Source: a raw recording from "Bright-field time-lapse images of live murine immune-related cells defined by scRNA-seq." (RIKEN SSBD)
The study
The depositors filmed single live mouse cells in bright field, then isolated them with an automated cell picker and profiled them by single-cell RNA sequencing, which gave each cell its type. One set covers three cell lines (T cell, leukemia, hematopoietic progenitor); another covers primary blood CD4+ T, CD8+ T and B cells.

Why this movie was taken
It is one of many recordings linking a live cell's appearance to its sequenced type. This cell was assigned to the leukemia line; the three lines were apparently imaged as a mixture (inferred from the file name). Greyscale transmitted light, Nikon Ti2-E, 20x objective, one focal plane; brightness is optical contrast and depends on focus, not a reporter. 30 frames, 1 min apart, 0 to 29 min. The field is a 32 x 32 µm crop, enlarged 4x to 0.08 µm per pixel, with fixed contrast and no frames dropped or averaged. The crop appears re-centred on the cell in each frame (inferred), so travel cannot be measured. No treatment or stimulus is recorded; medium, temperature and substrate are unknown.

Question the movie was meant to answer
What do the outline, surface and internal texture of a single live leukemia-line cell look like over 29 minutes, and do they change?

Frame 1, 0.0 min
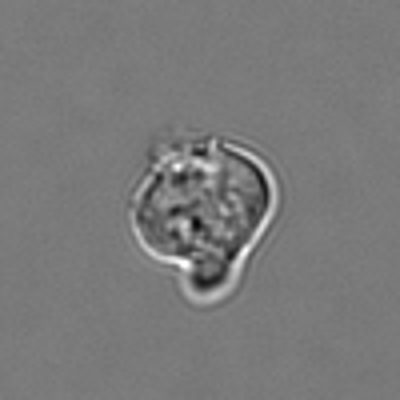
This is a single live mouse leukemia-line cell, a blood-type cell whose shape is set mainly by the actomyosin cortex beneath its membrane. In such cells, cortical tension normally works against internal pressure. Where the cortex weakens or detaches, cytoplasm can push out a smooth bleb, while actin polymerisation builds ruffles and thin projections, and a contracted rear can form a uropod. The movie asks whether this outline, surface and interior hold steady or are remodelled over half an hour, in a cell later typed by RNA sequencing.

The cell is already polarised rather than resting as a sphere. Its body, about 11 µm across, carries one blunt, smooth-edged lobe roughly 4–5 µm wide, joined through a sharp notch on one flank. The opposite pole has an irregular, broken edge with small projections, suggesting membrane ruffles or folds. The lobe could be a bleb, a broad pseudopod or a uropod; one frame cannot say which end leads, and re-centring hides any travel. The continuous rim elsewhere suggests an intact surface, and the coarse interior probably reflects organelles, vesicles and nuclear texture, although unlabelled contrast cannot separate them. Growth or retraction of the lobe will be the first test of whether the cortex is active.

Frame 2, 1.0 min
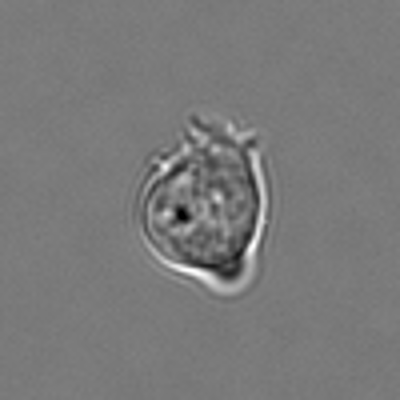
The cell's cortex is active: within a minute it has drawn much of the blunt lobe back into the body. The lobe has become a short, tapered nub, and the sharp notch beside it has opened into a shallow slope. A bleb shrinks like this when actin and myosin rebuild beneath its membrane and contract, but a contractile uropod shortening would look similar. The body has also narrowed from about 11 to 10 µm, with one flank straightening, so the whole cell is being reshaped, although some rolling could contribute.

At the opposite pole, the broken edge now resolves into separate projections about 1–2 µm long, with smaller ones on the adjoining shoulder. This supports actin-rich ruffles or microvillus-like folds, probably rearranged, though a focus shift could also have revealed them. The surface polarity persists: projections at one end, a smooth protrusion at the other. The compact dark spot inside may be a vesicle or granule, but focus alone could explain its stronger contrast.

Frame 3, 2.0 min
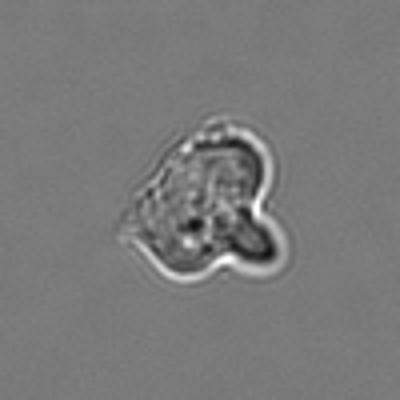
The cell has kept its front-back polarity while reshaping both ends. The smooth pole again carries a lobe, about 4 µm long and wide and pinched by notches on both flanks, where there was only a short nub a minute ago. The ruffled pole has become a broad, uneven margin ending in a pointed corner. Both poles and the paired dark and bright spots inside have turned in the same direction, so the cell probably rotated as a unit, and this is likely the same protrusion pushed out again.

A protrusion that shortens and returns at one pole fits a uropod squeezed by myosin contraction at its neck, with actin polymerisation spreading the opposite front. Repeated blebbing at a weak cortical site remains possible. Because the cell turns, some of the shortening I read as retraction at 1 min may have been a tilted view. The dark spot's persistence favours a real granule or vesicle.

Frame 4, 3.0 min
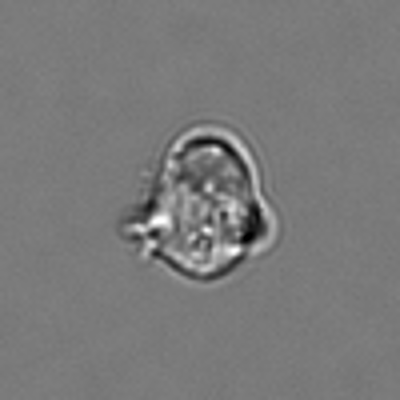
The cell seems to have tilted as well as reshaped itself. The smooth lobe, about 4 µm long a minute ago, is now a low bump roughly 1–1.5 µm high, and its two notches have nearly flattened. The cortex may have pulled it back. However, the body's lower margin has reversed its contrast while the upper margin has not, so parts of the cell now sit at different heights relative to focus, and a lobe swung out of plane would also look short. This weakens my earlier reading of repeated retraction and regrowth as a squeezed uropod.

The ruffled pole has changed too: its broad, uneven margin has narrowed to a compact tuft of projections about 2–3 µm long, leaving the neighbouring flank smoother. Actin-rich folds were probably gathered or withdrawn there, with tilt contributing. The two poles stay on opposite sides, so polarity survives. The large dark spot can no longer be followed with confidence among the reordered internal texture.

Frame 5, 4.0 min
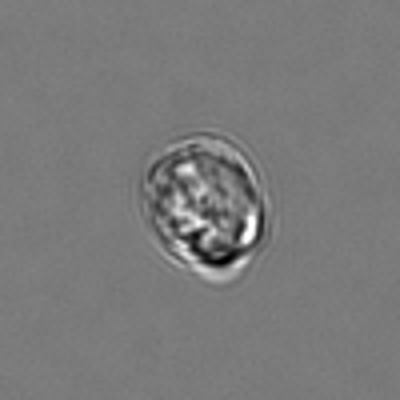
The cell has rounded up, losing the clear two-ended shape it had kept for three minutes. Its outline is now a compact oval about 9–10 by 11–12 µm, and the tuft of projections no longer breaks it. Cortical tension may have drawn the actin-rich folds back into the surface. Equally, the cell may have rolled so that the tuft lies above or below the body; the coarse ridges now crossing its interior could be those folds seen face-on, or organelles.

One smooth, low cap remains, about 4 µm wide and 1–1.5 µm high, roughly a quarter-turn or less from the previous bump. It could be the same lobe carried round by rotation or a fresh bleb, and a one-minute gap cannot decide. A pale band also separates the outer rim from a darker inner contour along one flank. It may be organelle-poor peripheral cytoplasm, but an edge at another height would look similar. Polarity is therefore hidden or lost, and the projections' return would help tell which.

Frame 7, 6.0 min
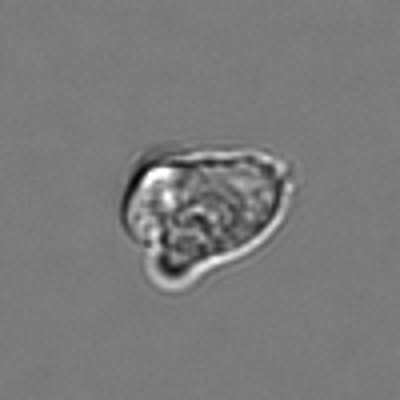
The cell's rounding was brief. By 5 min it has two pointed corners at opposite sides of a broadened body, and the low cap has become a necked lobe about 5 µm wide and 3–4 µm long. The lobe lies where the cap was, so the cap was probably the same protrusion, either seen tilted or pushed out again by cortical contraction. My 4 min suggestion that polarity might be lost now looks unlikely, although its axis is less simple than two opposed poles.

By 6 min the cell spans about 13 µm. One corner has given way to a smooth, broad bulge with reversed edge contrast, probably lying at another height, while the other remains pointed. The lobe has shortened and its neck opened on one flank, leaving a sharp notch beside the bulge. Local actomyosin tightening and relaxation could do this, with tilt contributing. Unequal changes around the outline are hard to explain by rigid rolling alone, so active cortical remodelling is favoured, but bleb and uropod remain unresolved.

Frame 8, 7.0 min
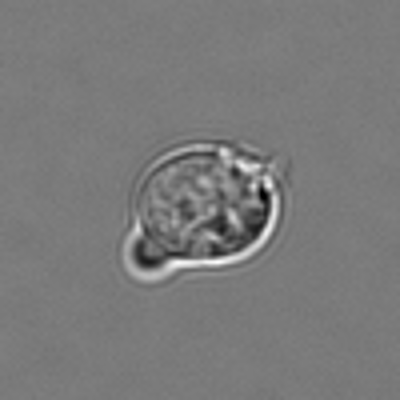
The cell has returned to a clear two-ended shape, so its polarity outlasted the episode of distortion. The broad side bulge is gone, and the body is now a smooth oval about 10 by 12 µm. Cortical tension probably drew the bulge in as the cell settled back to a more level position; its edge contrast now matches the rest of the rim, so tilt explains part of the change.

The lobe is again rounded, about 4 µm wide and 2–3 µm long, with one sharp notch and one sloping flank. Directly opposite, the pointed corner has become a broken, folded margin about 5 µm long, probably actin-rich ruffles. This nearly repeats the arrangement at 0 min, which favours one lasting axis over unrelated blebs appearing at random sites. A faint contour crosses the lobe's base and its interior looks smooth, hinting that large organelles are excluded. That would suit a bleb, but a small uropod out of focus could look similar.

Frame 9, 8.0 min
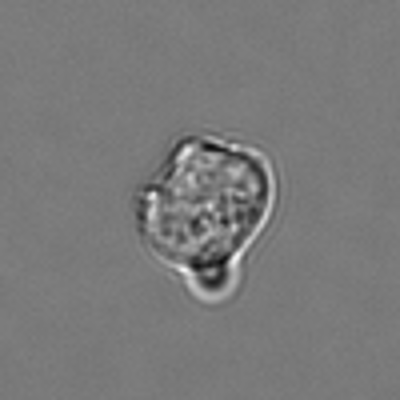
The cell has turned in the plane while keeping its lobe, and its folded margin has spread. The lobe swung about 50° around the body, still roughly 4.5 µm wide and 3 µm long. Rigid rotation by that angle would keep the folds opposite it, but they now continue around one flank, covering roughly twice as much outline as at 7 min. Two blunt corners there flank a shallow dent about 5 µm across. Actin-driven ruffling probably extended along that side while the cortex between the corners pulled inward, though reversed edge contrast suggests this side lies at another height, so tilt may exaggerate it.

The lobe's neck is now notched on both sides, with a dark band across its base. This fits a contractile actomyosin ring but could be a membrane fold. A small bright spot inside slightly weakens my organelle-free reading, although it may be a focusing effect. A lobe surviving the turn at similar size favours one lasting protrusion over a brief bleb.

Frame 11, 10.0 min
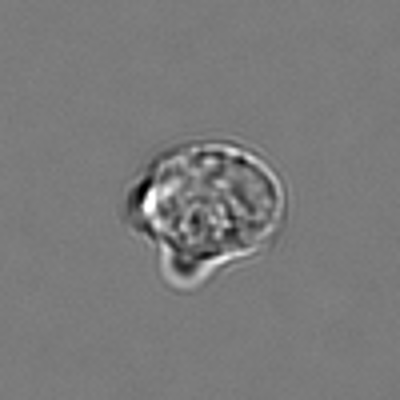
The cell keeps its lobe while rearranging the surface around it. By 9 min the shallow dent and its two flanking corners had smoothed into a continuous flank, while the lobe kept its reach and length of about 3 µm, with a thin dark line across its base. The dented cortex probably relaxed, but without visibly forcing cytoplasm into the lobe.

By 10 min the lobe is shorter, about 2.5 µm, and one side of its neck slopes into the body. A new cap about 5 µm wide and 2 µm high stands on the neighbouring flank. Its strong, reversed edge contrast places it at another height, so it may be a fresh bleb or ruffle, or folds rolled into view.

The pole opposite the lobe is now smooth, which weakens my 7 min idea of one lasting axis: the lobe persists, but the protrusive region facing it does not. Rolling could still hide folds there, and bleb versus uropod remains open.

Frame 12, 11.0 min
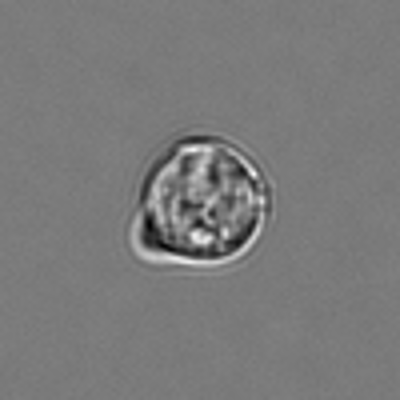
The cell has rounded up again, much as it did at 4 min, and its cortex has probably tightened more evenly around the body. The body has gone from a flattened oval about 11 by 9 µm to a nearly circular outline about 10 µm across. The lobe is now a low, blunt corner, roughly 5 µm wide and 1–1.5 µm high, and its neck has opened into gentle slopes. Actomyosin contraction could have returned its cytoplasm to the body, though a tilted lobe would also look short.

The lobe also lies about 30° further round, toward where the cap stood. The cap is gone, so it was either a brief bleb or ruffle that was reabsorbed, or folds that rolled out of view; reversed edge contrast along that flank keeps rolling possible. A few micrometre-scale irregularities on the far flank may be small projections. A new bright patch near the lower margin could be a vesicle, but the interior has changed too much to trace it.

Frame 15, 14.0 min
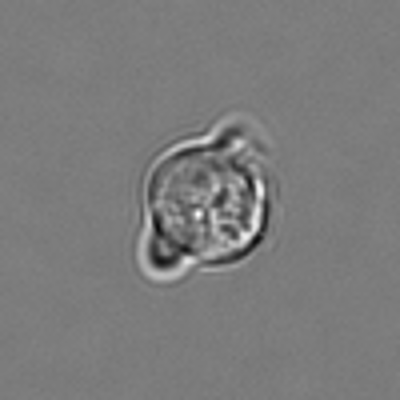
The cell resumes vigorous protrusion after its brief rounding, while keeping its smooth lobe. At 12 min the lobe is still short, and the flank beside it carries a pale, organelle-poor crescent, perhaps a broad shallow bleb or thin sheet, or an edge at another height. The far side carries a spike about 2.5 µm long beside a thin, straight margin, probably an actin-supported ruffle seen edge-on. Within a minute the crescent is gone and the spike has given way to a short, ragged tuft, through actin disassembly, folding or tilt, as the lobe swings about 50° around the outline and lengthens into a necked knob.

At 14 min the lobe, about 4 µm wide and 3 µm long, moves only about 20°, yet the tuft's flank is smooth and a blurred cap 4–5 µm wide stands almost opposite the lobe. The tuft lay only about 100° from the lobe, so in-plane turning cannot explain this; either a new bleb or ruffle formed, or the cell rolled around its lobe axis. My 10 min doubt about a lasting axis was too strong: protrusion repeatedly returns to the far side, though its position wanders. Bleb and uropod remain possible.

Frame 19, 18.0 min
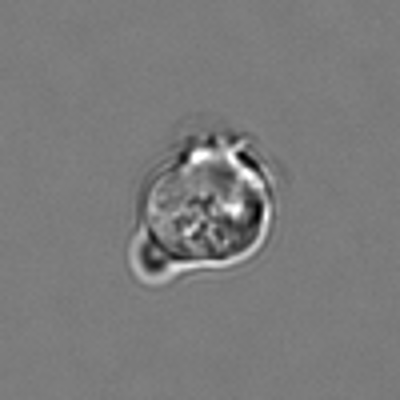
The cell repeatedly rebuilds its protrusive side while its lobe remains nearly fixed as the stable pole. By 15 min the side away from the lobe carried a broad wedge about 6 µm wide, probably a thin actin-rich sheet. A minute later a ragged tuft stood in its place, as if the sheet had buckled into ruffles. By 17 min the tuft was gone, leaving a rounded body with a beaded margin, perhaps small remaining folds. At 18 min a new crown of projections, 5–6 µm wide, stands on the opposite side of the lobe's axis.

The lobe kept its neck and held its direction within about 15°, narrowing only slightly to about 3.5 µm. In other cells an ordinary bleb retracts over 1–2 min (PMC4632591), so one such bleb is unlikely. A uropod would last, but so can a stabilised bleb: zebrafish progenitor cells keep a balloon-like bleb at their leading end (PMC4328143). Persistence therefore does not say which end is the rear. In-plane turning cannot explain the projections' relocation. New actin assembly could, but so could rolling around the lobe's axis; the strongly altered flank contrast allows both.

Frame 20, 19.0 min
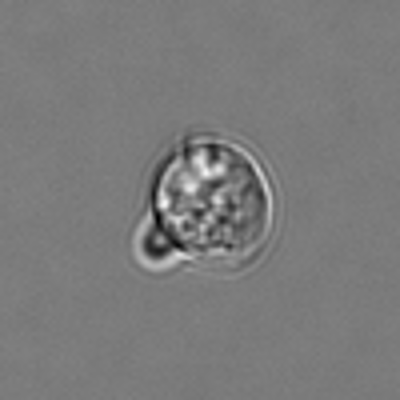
The cell has dismantled or hidden its front of projections within a minute, while its rear-like lobe has stayed in place. The crown of projections is gone from the side facing away from the lobe. A smooth arc replaces it, broken only by a small cleft at the crown's former edge, and the body is now nearly round, about 9.5 by 10.5 µm. Actin disassembly and cortical tension could have drawn the folds in. However, bright patches just inside that arc may be the same folds seen face-on, and the reversed edge contrast has moved from one flank to the other, so rolling around the lobe's axis probably contributes.

The lobe remains about 4 µm wide and 2.5–3 µm long, with a dark band across its base, adding to the case for a maintained uropod-like neck. Beside it, a faint, organelle-poor crescent about 1 µm deep now lies outside the granular cytoplasm; it may be a shallow bleb or thin sheet starting, or an edge out of focus.

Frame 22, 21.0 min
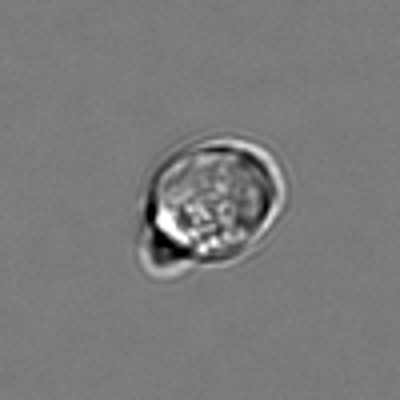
The cell briefly re-forms a front opposite its rear-like lobe, then smooths it. At 20 min, fine projections, one about 2 µm long, stand along the far margin, probably on actin-supported folds; by 21 min only a blunt, smooth corner remains. Actin disassembly and cortical tension could have withdrawn them, though thicker, brighter rim contrast suggests tilt or defocus too.

The lobe's neck also changes. At 20 min its base broadens and the dark band weakens, as if body and lobe were more openly connected. By 21 min the lobe is shorter, about 2 µm, with intense paired bands across its base. A tightened actomyosin neck fits, but a tilted membrane fold could bend light similarly.

The organelle-poor crescent at 19 min did not grow into a separate bleb: by 20 min granular cytoplasm reaches the rim there. Coarse granules lie mainly in the half nearer the lobe, with smoother texture beyond. In migrating leukocytes the nucleus often sits ahead of the organelles, so this mildly supports a uropod.

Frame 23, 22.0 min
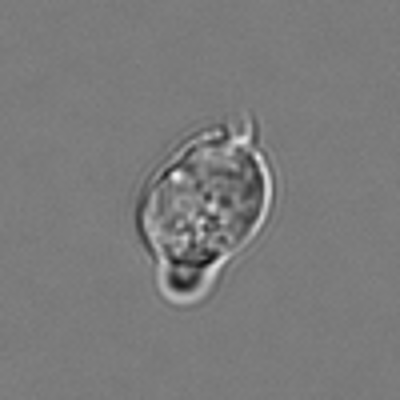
The cell stretches out along its front-rear axis again, with a new protrusion almost directly opposite the lobe. Where the far margin was smooth, two fine parallel lines now project about 2 µm, beside a thin, beaded margin. They could be two spikes or the edges of one narrow fold, probably supported by actin. The blunt corner seen at 21 min lay farther round the flank even after allowing for the lobe's roughly 30° swing, so it probably did not simply sharpen in place.

The lobe has lengthened to about 3.5 µm while staying 4–4.5 µm wide. Cytoplasm may have been pressed into it as the body narrowed, but the cell has also levelled: the intense paired bands at the base have faded to one thin, curved dark line. Tilt therefore probably caused much of the contrast I linked to a tightened neck at 21 min. Coarse granules remain concentrated in the half nearer the lobe, so the internal polarity persists and still mildly favours a uropod.

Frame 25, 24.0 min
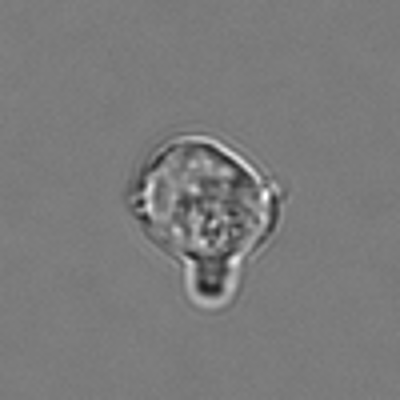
The cell abandons its elongated form within a minute and shifts surface activity to its flanks, while its rear-like lobe enlarges and then straightens into a finger. By 23 min the two-pronged projection is gone, leaving a low, ragged far margin on a rounded body about 10.5 µm across; actin disassembly may have withdrawn it, or tilt folded it over the body. By 24 min the pole opposite the lobe is smooth, with a tuft about 1–1.5 µm long on one flank and a smaller fold on the other, each roughly 90° from the lobe. Turning in the plane cannot produce this pair, but new ruffling or rolling around the lobe's axis could.

The lobe grew mainly by 23 min. At 24 min it is no longer, nearly 4 µm by about 4.5 µm, but both sides of its neck are now notched. The dark band across its base is interrupted in the middle, suggesting open continuity with body cytoplasm, so I had put too much weight on that band as a tight actomyosin neck. Granules still lie mainly in the half nearer the lobe, so this pole remains more stable than any single front.

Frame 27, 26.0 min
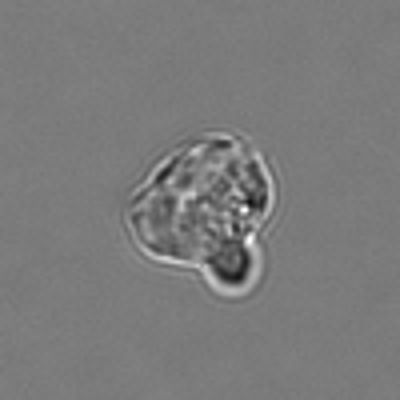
The cell again builds a short-lived set of projections opposite its rear-like lobe, then withdraws it while its body becomes lopsided. At 25 min, spikes about 2 µm long stand almost directly opposite the lobe, with a ragged margin running 4–5 µm along the adjoining flank. These are probably actin-supported ruffles. By 26 min that side is a smooth, nearly straight edge ending in a blunt corner, so the folds were drawn in or tipped out of view.

The flank between this margin and the lobe bulges at 25 min with reversed edge contrast, then regains a crisp rim, so tilt explains part of its change. The lobe survives, rounding from a finger into a knob about 5 µm wide and slightly over 3 µm long. Its base now lacks a continuous dark band, supporting open continuity with the body. Granules lie mainly toward the opposite flank from the bulge, so cytoplasm probably redistributed, or the cell rolled. A stable lobe facing transient ruffles suits a uropod, but a lasting bleb could show the same pattern.

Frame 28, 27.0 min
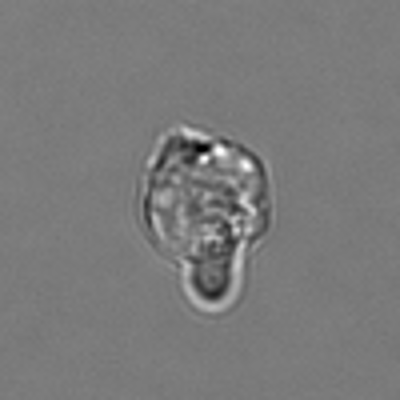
The cell lengthens its rear-like lobe into its longest finger so far and builds another ruffled margin almost opposite it. The lobe grows from slightly over 3 µm to about 4 µm on one side and 5–6 µm on the other, while staying about 5 µm wide. Meanwhile the lopsided body rounds to about 10–11 µm, so a tightening cortex may have pressed cytoplasm into the lobe. The body's rim contrast has reversed but the lobe's has not. Tilt may therefore have exposed more of its base, though the lobe itself probably stayed near the same height.

At the far pole, an angular, uneven margin about 5 µm wide, with strongly contrasting spots beneath, is probably an actin-rich fold. The blunt corner at 26 min lay too far around for the lobe's roughly 20° swing to carry it here, so new ruffling or rolling is needed.

Granules now reach the lobe's open base, which supports the lobe being part of the cell and continuous with its cytoplasm. This does not separate a uropod from a bleb, since a bleb is filled by cytoplasm too.

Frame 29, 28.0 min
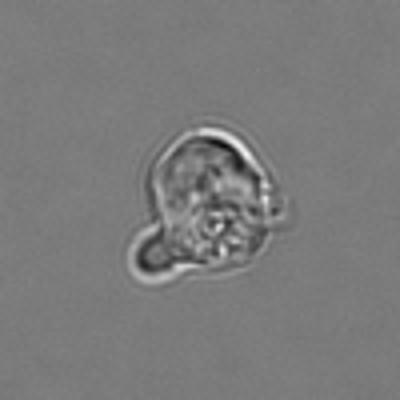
The cell swings its long lobe sideways and smooths the margin opposite it, with little real loss of the lobe. The lobe moves about 50° round the outline and looks more compact, yet its tip reaches nearly as far from the body's centre as a minute ago. The body has lengthened to about 9 by 12 µm, and one side of the neck is now a sharp notch with the body's contour running partway across the base; the other slopes into the flank. Reshaping of the body around the neck, with some tilt, therefore explains more of the change than contraction of the lobe. The notch also tempers the wide continuity I inferred at 27 min.

The coarse granules do not clearly swing with the lobe, and the interior pattern does not match a simple turn of the whole cell. The margin did not follow either: the angular fold has given way to a smooth arc, and a small tuft, about 1.5 µm long, stands farther round the flank. The lobe may have shifted relative to the cell's contents, or the cell rolled. The smoother half may contain the nucleus, but this does not settle whether the lobe is a uropod.

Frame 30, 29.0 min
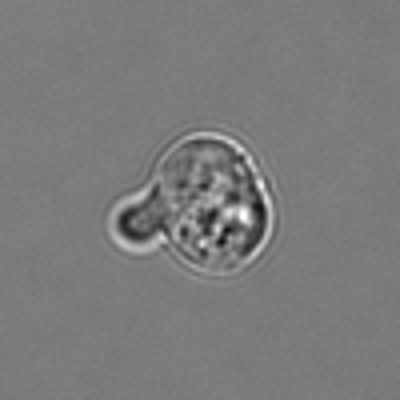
The cell ends the recording still polarised: its surface smooths again while the lobe keeps about the same size, 3–4 µm long. The tuft is gone, leaving a continuous rim with slight beading along its former flank. Its actin-supported folds were probably drawn in, or rolled over the body. The lobe looks freer of the body mainly because its neck has reshaped, and its tip lies slightly nearer the body's centre than before.

The lobe swings about 30° round the outline, and its neck reverses: the notched flank now slopes, and the sloping flank is notched. The coarse granules lie to one side of the lobe and toward the far flank rather than at its base. The lobe therefore shifted relative to the contents, or the cell rolled, so the internal polarity is not tightly tied to the lobe.

Over 29 minutes, the cell repeatedly changed outline and surface but kept or regained one smooth lobe. This persistence argues against a single ordinary bleb. A uropod or a stabilised bleb remains possible, since without cortical markers or measurable travel neither the lobe's nature nor the leading end is shown.

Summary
This leukemia-line cell behaves as a polarised cell with a persistent smooth pole and a restless surface elsewhere. In such cells, cortical actomyosin tension is known to balance internal pressure, while actin assembly supports ruffles and spikes. Here one smooth lobe, usually 4–5 µm wide, was present from 0 min. It flattened to a nub or low bump at 1, 3–4 and 11–12 min, and each time a lobe returned. From 13 min it stayed distinct, reaching farthest at 27 min and keeping nearly that size to 29. Away from it, projections appeared and vanished within one or two minutes, as a cap at 14, a crown at 18, two prongs at 22 and spikes at 25 min. The body alternated between near-round, with a smaller projected area at 4, 11 and 19 min, and distorted, most strongly at 6 min. Cortical contraction and actin turnover probably drove much of this, but rolling and tilt contributed: the body's rim contrast kept reversing, while the lobe's did not. A uropod-like rear is plausible, without proof.

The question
The movie answers partly. The outline clearly changes: a lobed body at 0 min, a distorted, pointed one at 6, a near-round body with a lobe and cap at 14, an elongated one at 22 and a smooth, lobed one at 29. The surface alternates between smooth rim and transient projections (0, 14, 18, 22, 25 and 29 min). The interior stays coarsely granular and its pattern rearranges, but single granules cannot be followed reliably. One focal plane and one-minute gaps leave true remodelling mixed with rolling, and lobe identity through 3–4 and 11–12 min is inferred. Travel, and therefore which end leads, cannot be judged.

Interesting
1. The smooth lobe outlasts the surface projections, and its rim contrast never reverses, so it probably stays near one height. Ordinary blebs retract over 1–2 min (PMC4632591), but stable blebs can persist at a cell's front (PMC4328143). In another filmed cell of this line, a thin fibre trails from the tip of a similar knob, as from a cell rear; none is visible here. I am confident the lobe persists from 13 min, but only weakly favour a uropod. Imaging labelled myosin, ezrin and F-actin in 3D, with travel recorded and myosin inhibited, would separate them.

2. Projections recur away from the lobe but at shifting positions (14, 18, 22, 25 min). A front may be repeatedly rebuilt without settling, perhaps because adhesion or guidance is weak. Confidence in recurrence is high, but low in true relocation, since the cell may roll. The lobe's own direction wandered over about 140°, no more confined than random turning could give, so it gives no clear sign of anchoring. Fast volumetric imaging of F-actin, on adhesive and non-adhesive substrates, would test this.

3. Coarse granules lie mainly in the half nearer the lobe at 20–25 min, then lose that bias and lie to one side at 29 min, while the lobe's interior often looks smoother. Organelles may be polarised but only loosely coupled to the lobe. Confidence is low because focus affects texture. Nuclear, mitochondrial, lysosomal and centrosome labels could test this, with microtubule disruption.

